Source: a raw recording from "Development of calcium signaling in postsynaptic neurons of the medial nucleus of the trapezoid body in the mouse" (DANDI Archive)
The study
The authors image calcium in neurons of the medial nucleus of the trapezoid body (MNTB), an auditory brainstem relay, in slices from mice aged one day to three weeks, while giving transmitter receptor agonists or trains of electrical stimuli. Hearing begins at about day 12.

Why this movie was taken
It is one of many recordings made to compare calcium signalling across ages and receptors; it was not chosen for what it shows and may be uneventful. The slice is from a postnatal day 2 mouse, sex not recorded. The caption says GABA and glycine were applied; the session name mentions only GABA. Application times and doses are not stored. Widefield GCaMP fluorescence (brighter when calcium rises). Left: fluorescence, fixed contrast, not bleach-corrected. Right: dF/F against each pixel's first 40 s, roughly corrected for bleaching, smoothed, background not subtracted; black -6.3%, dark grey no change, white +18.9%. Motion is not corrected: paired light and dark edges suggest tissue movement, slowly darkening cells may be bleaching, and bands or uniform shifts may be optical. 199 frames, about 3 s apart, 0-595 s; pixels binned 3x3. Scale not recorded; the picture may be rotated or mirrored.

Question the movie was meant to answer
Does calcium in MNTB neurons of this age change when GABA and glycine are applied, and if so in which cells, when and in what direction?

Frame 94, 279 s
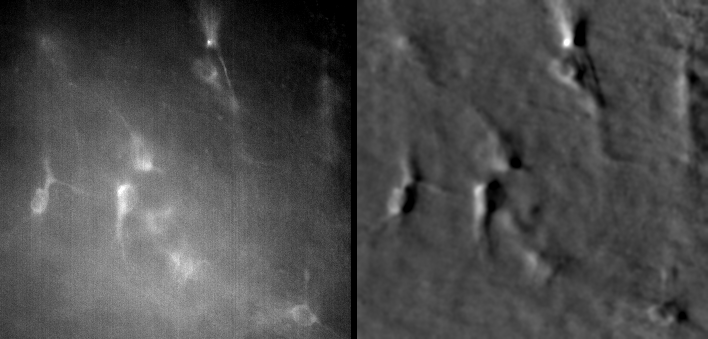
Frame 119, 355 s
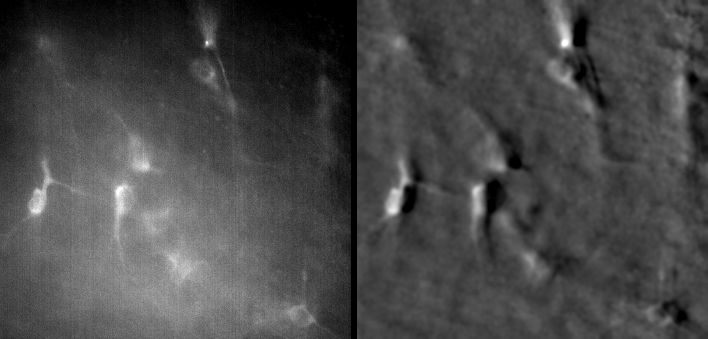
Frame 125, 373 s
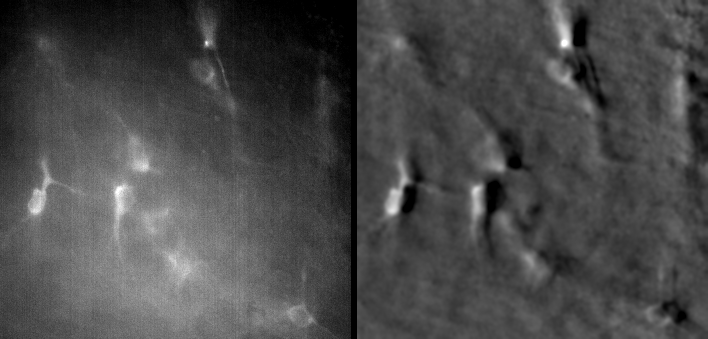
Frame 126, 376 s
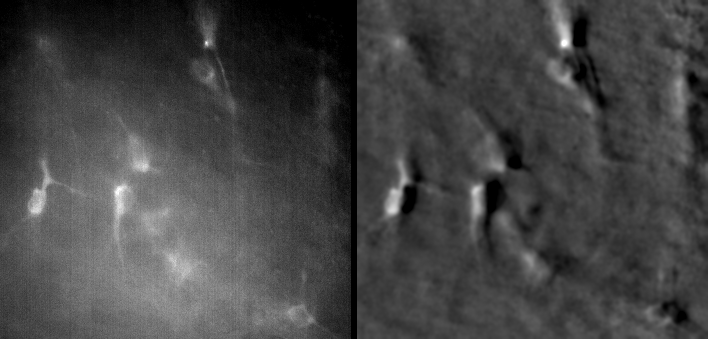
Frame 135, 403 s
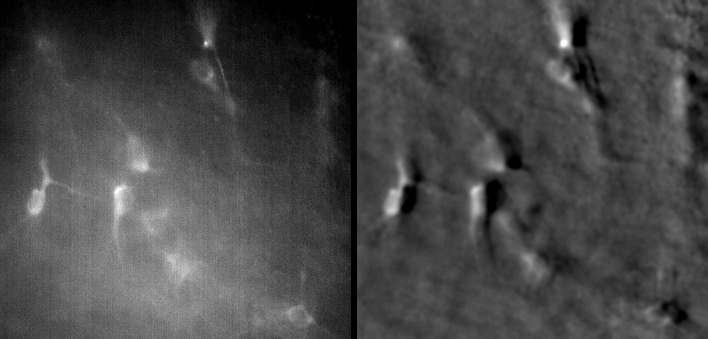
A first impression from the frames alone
Large, long-lasting calcium rise in one neuron that starts in the dendrite and reaches the soma seconds later. Frames and notes: the branch point begins to brighten at 279 s and is nearly full by 285 s, the soma passes half its rise near 290 s, and its signal over local tissue about doubles by 313-316 s. At 288 s the dendrite is already clearly bright while the soma is only starting, and by 304-322 s both are bright. The other followed somata change by about 1%. Established: depolarization that spreads through a compact neuron opens calcium channels almost at once everywhere, so a lag of seconds is unusual for a bath agonist acting on the whole cell. Inference: calcium may enter or be released locally in the dendrite and spread as a regenerative wave, or a dendritic synaptic input may drive the cell into sustained depolarization. A smaller dendrite also fills faster than a soma for the same entry per membrane area, so the lag does not prove a dendritic origin. Injury of this one cell is also possible.

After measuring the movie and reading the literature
Calcium rise in newborn neuron begins in dendrite
In one brain slice from a two-day-old mouse, one auditory neuron showed a brief calcium flash around the fork of its dendrite but not in its cell body, and about 20 seconds later a second rise began at the same fork and one 3-second frame later involved the whole cell, while seven other structures measured showed no step.

This is one event in one cell (1 of 1 with an in-focus dendrite; 0 of 5 other movies repeat the fork-first start, and none tests it well). Mechanism and drug link are untested: there is no pharmacology, voltage record, fast imaging or drug time.

The rise itself is real. The slice drifts smoothly, and after alignment the change has the shape of the whole neuron. The soma's signal above its surround rose 1.77-fold, 45 noise units, and 0 of 7 other structures stepped. It partly recovered, then rose again at about 460-510 s, in the soma and hardly at the fork, so not every rise of this cell is fork-led.

At 282 s the fork had made nearly 60% of its rise and the soma at most 8%; at 285 s soma and upper dendrite jumped together, and the soma climbed for about ten more seconds. The lag at onset is thus one or two frames; the 6-8 s lag at half-height probably reflects slow filling of the soma (inference). No sweep through the soma is resolved, though a wave faster than one frame could be missed.

The strongest evidence was missed in the first reading. At 258-264 s the fork and trunk lit up (10 and 7 noise units), with weaker signal in the adjoining mid and right dendrites, then faded by about 270 s. Soma and upper dendrite stayed flat. The place matches the first frame of the later event to under a pixel. Faster filling does not explain that. Going the other way, the thin process below the soma, far from the fork, may rise as early as the fork in one measurement but not another; it is too dim to settle, and if true would favour whole-cell depolarisation.

Could processing create it? The left panel is binned 3x3, eight-bit and unsmoothed; binning and clipping at the peak cannot make a three-frame flash or an early onset. My alignment only interpolates space. Widefield projection is a real limit: a bouton, axon or glial process over the fork could supply the precursor. Injury also remains possible.

The best reading is a local dendritic event that occurred twice, the second time followed by the whole cell. That it triggered the cell is inferred from order.

The source paper averages cells and reports small, infrequent P2 responses; I found no dendritic measurement in what I read. The nearest opened work shows dendrite-before-soma calcium in depolarised hippocampal cultures, with delays up to about 1 s. What is left as new is a fork-centred precursor in a neonatal MNTB neuron, not found in nine searches.

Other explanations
1) Faster filling of thin parts during whole-cell depolarisation. FOR: likely explains the slow 10 s somatic climb; the thin lower process may also lead; dendrite-first order is known (PMC9795003). AGAINST: precursor with flat soma and flat upper dendrite; upper dendrite lags the fork by about 3 s. As whole explanation 0.2.
2) Regenerative store-release wave from the fork. FOR: focal start. AGAINST: no sweep resolved, soma top and bottom differ by 0.6 s. A wave crossing in under 3 s is not excluded. 0.25 (a form of local origin).
3) Precursor in another structure over or touching the fork (bouton, axon, glial process). Widefield overlap cannot be excluded; GlyT2-driven terminals may carry GCaMP. AGAINST: centroid and shape match the first frame of the cell's own event. 0.15.
4) Injury of this cell. FOR: only this cell, and it stays raised to the end. AGAINST: partial recovery, no obvious swelling. 0.15, as context rather than alternative to a fork origin.
5) Motion, focus or optical artefact: registration, cell shape and the seven silent structures speak against it. <0.02.
6) Uniform bath drug response: timing unknown; 0 of 7 others step, and the same-mouse movie rises earlier and field-wide. Poor fit alone, though the drug may have enabled the event.

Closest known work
NEAREST OPENED: PMC9795003 (passages): cultured hippocampal neurons; depolarisation raises calcium first in dendrites, then sub-membrane, centre and nucleus, with dendrite to sub-membrane delays up to about 1 s. Same order. Left as new here: a fork-centred precursor without the soma, in a P2 MNTB neuron. Even that has a precedent in kind, since the paper cites localised spontaneous release in hippocampal dendrites (Manita & Ross; Miyazaki & Ross, not opened).
PMC13679670 (opened): same dataset, age and agonists; cell-averaged responses only.
PMC9640570 (abstract only): hot-spot dendritic calcium spikes in PV interneurons.
PMC3470566 (abstract only): modelled dendritic origin of GABA-A excitation.
PMC13197447 (abstract only): non-calyceal excitatory inputs on MNTB soma and dendrites, a possible local source.
From memory, a lead only: dendritic calcium responses to glycinergic/GABAergic synapses in neonatal LSO (Kullmann and Kandler), not found by the search.

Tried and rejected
Drift, focus or bleaching as cause: rejected. Single sigmoid fits have a baseline containing the precursor; replaced by bootstrapped crossings. Automatic step search in six movies: main event is the only hit here, many cell steps in rec_16244153; four patches mapped there show no clear dendrite-first start. It does not test for small precursors elsewhere. Same-mouse soma/dendrite comparison: dropped, field-wide brightness changes dominate. P7 hits look partly like motion and are not counted.

